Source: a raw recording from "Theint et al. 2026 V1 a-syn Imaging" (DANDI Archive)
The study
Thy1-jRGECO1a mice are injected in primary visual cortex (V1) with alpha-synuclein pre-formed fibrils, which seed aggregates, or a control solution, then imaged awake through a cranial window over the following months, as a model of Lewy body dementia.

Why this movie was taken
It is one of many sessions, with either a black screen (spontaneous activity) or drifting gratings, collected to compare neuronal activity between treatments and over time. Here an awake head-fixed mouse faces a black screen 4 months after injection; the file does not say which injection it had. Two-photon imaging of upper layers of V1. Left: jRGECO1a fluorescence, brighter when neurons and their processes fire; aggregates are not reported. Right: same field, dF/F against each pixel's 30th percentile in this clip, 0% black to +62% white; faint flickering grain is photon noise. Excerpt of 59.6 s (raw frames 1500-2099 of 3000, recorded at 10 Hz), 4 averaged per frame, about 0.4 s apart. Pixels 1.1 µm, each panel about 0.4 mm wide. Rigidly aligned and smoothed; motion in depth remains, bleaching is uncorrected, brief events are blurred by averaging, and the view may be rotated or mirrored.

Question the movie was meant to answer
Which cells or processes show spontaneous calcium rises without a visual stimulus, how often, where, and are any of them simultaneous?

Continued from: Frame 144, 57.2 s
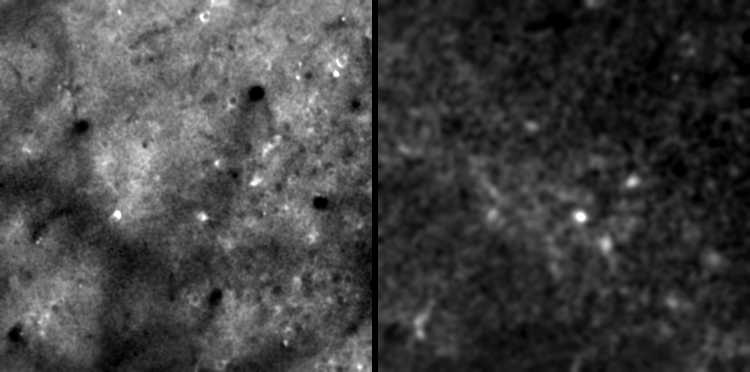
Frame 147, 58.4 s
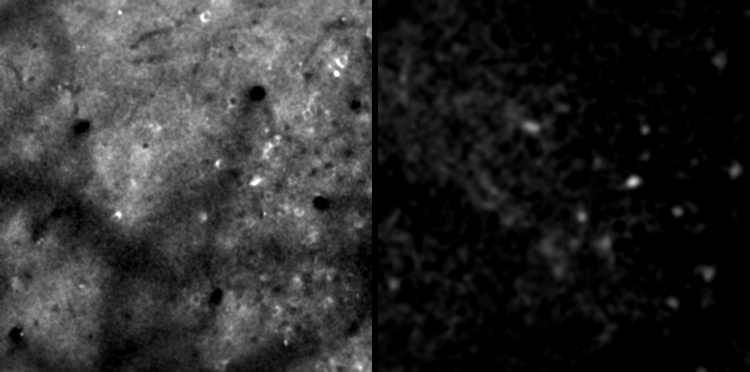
The field holds a small set of bright cells that was seen before, so refocusing and firing are hard to separate here. The second central body, up at 57.2 s, loses about a third by 57.6 s and half by 58.0 s, and its former partner does not return. An elongated soma about 70 µm away, already bright at 57.2 s, peaks at 58.0 s and stays up at 58.4 s. A soma on the cell-rich side joins only at 58.0 s and is weak 0.4 s later.

These are the same cells that brightened together at 6.8-8.0 s, and the oblique and looping strands near the centre return with them. The fine texture of tissue far from them also matches that earlier moment, most closely at 58.0 s. The brain has therefore probably moved back to the same plane. The elongated soma follows this shift closely, so it may be in focus rather than spiking. The second central body is weakest when the match is best, so its decline probably does reflect calcium clearance.

The neuropil darkens first on the cell-rich side, then nearly everywhere, as expected if a tilted plane shifts in depth; the several weak cell-rich sites at 58.4 s may have the same cause. No population burst occurs.

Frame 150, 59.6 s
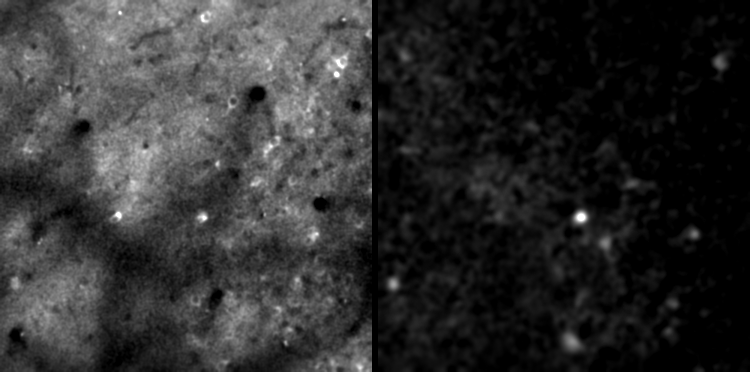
The excerpt ends with one central neuron firing hard while a few others join at different times. This is the second central body, which had faded by 58.0 s: it is still low at 58.4 s, climbs at 58.8 s and reaches about 90% above rest, saturating the scale, at 59.2 and 59.6 s. It climbs while the tissue pattern is drifting back from the shifted plane of 57.2-58.4 s, and it was weakest when that shift was greatest. Real calcium entry is therefore likelier than refocusing, although some shift remains. The build-up suggests spikes adding calcium faster than it is cleared. Meanwhile the elongated soma about 70 µm away fades in step with the returning plane, so its drop need not mean that it stopped firing.

A weak site about 40 µm from the central neuron persists throughout; it has brightened with this neuron before and with the same plane shift, so it could be a neighbour or a structure brought into focus. A diffuse body at the edge of the cell-rich side appears at 59.2 s, and three widely spaced somata rise at 59.6 s. Shared input, chance or depth motion could explain that overlap. Across this minute, spontaneous firing remained a sparse relay with small, shifting coincidences and no clear population burst.

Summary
Spikes let calcium into these mostly excitatory V1 neurons and brighten jRGECO1a; the signal fades as calcium is cleared, with a half-decay near 0.4 s in V1 (PMC4846379). Without visual drive, the upper layers ran a sparse, staggered relay. An already bright central body was active at 0.0 s, then single somata and small groups rose and faded, mostly within 0.4-2 s. An edge neuron fired with its attached process, probably a dendrite, at 24.8-25.6 s and again at 46.0 and 48.8 s. Four cell-rich somata overlapped at 37.2 s and five neurons at 39.2 s. One cell-rich soma saturated the dF/F scale at 37.6, 42.8-43.6 and 52.4 s, probably in separate bursts. A second central body, about 60 µm from the first, was saturating at 59.2-59.6 s. The brain also moved: the tissue texture of 6.8-8.0 s returned at 57.2-58.4 s, bringing the same cells and strands into view.

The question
The movie answers it partly. Somata show clear spontaneous rises, most securely at 25.2, 30.8, 42.8-43.6 and 55.6-56.0 s, where they far exceed the neuropil. They occur across the field, often on the cell-rich side. Rates differ: the opening body rose about a dozen times in the minute, one ring-shaped neuron beside a vessel had three clear bouts (8.8-10.4, 14.4-16.0, 39.2-39.6 s), and a different one, beside another vessel, rose at 0.8 and 50.4 s. Exact rates are unsafe because weak events and focus shifts mix. The edge neuron's process brightened with its soma, but isolated branches (11.6, 43.6, 58.0 s) are uncertain. Small groups overlap, but 0.4 s averaging cannot show simultaneous spikes. Six frames had five or more strong sites; shifting each site's events independently in time gave about three on average and six at the upper 5%, so the coincidences barely exceed chance. No clear population burst occurs. One session with unknown treatment says nothing about alpha-synuclein.

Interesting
1. Coincidences can follow brain motion. At 6.8-8.0 and 57.2-58.4 s the second central body, an elongated soma and several other sites were bright while tissue more than 100 µm away took on the same altered texture. The elongated soma follows that texture closely, but the second central body also rises without it (54.8-55.6 s) and peaks as it fades (59.6 s). Such depth shifts are known to distort apparent links between activity and running (PMC7318612). Confidence is fairly high for a plane shift, low for what the animal was doing. Record locomotion and pupil with fast z-tracking.

2. Some persistently bright bodies still respond: the elongated body near the penetrating vessel flared at 6.0 and 38.8 s. A bright resting signal could mean strong expression, raised calcium, or non-responsive sensor in lysosomes, which is known in Thy1-jRGECO1a mice (PMC6181368). Confidence is moderate that these are living, active neurons, low about the cause. Post-hoc staining for LAMP-1 and phospho-synuclein would separate these.

3. The two central neurons overlapped at 47.2 and 55.2-56.8 s, but across the minute their traces barely correlate (r about 0.1). Two cell-rich neurons about 100 µm apart, co-active at 46.0 and 51.2 s, correlate better (r about 0.45), but they were picked after the fact. Confidence is low. Test the pair in the rest of the recording at 10 Hz against time-shuffled events, then try single-cell photostimulation.

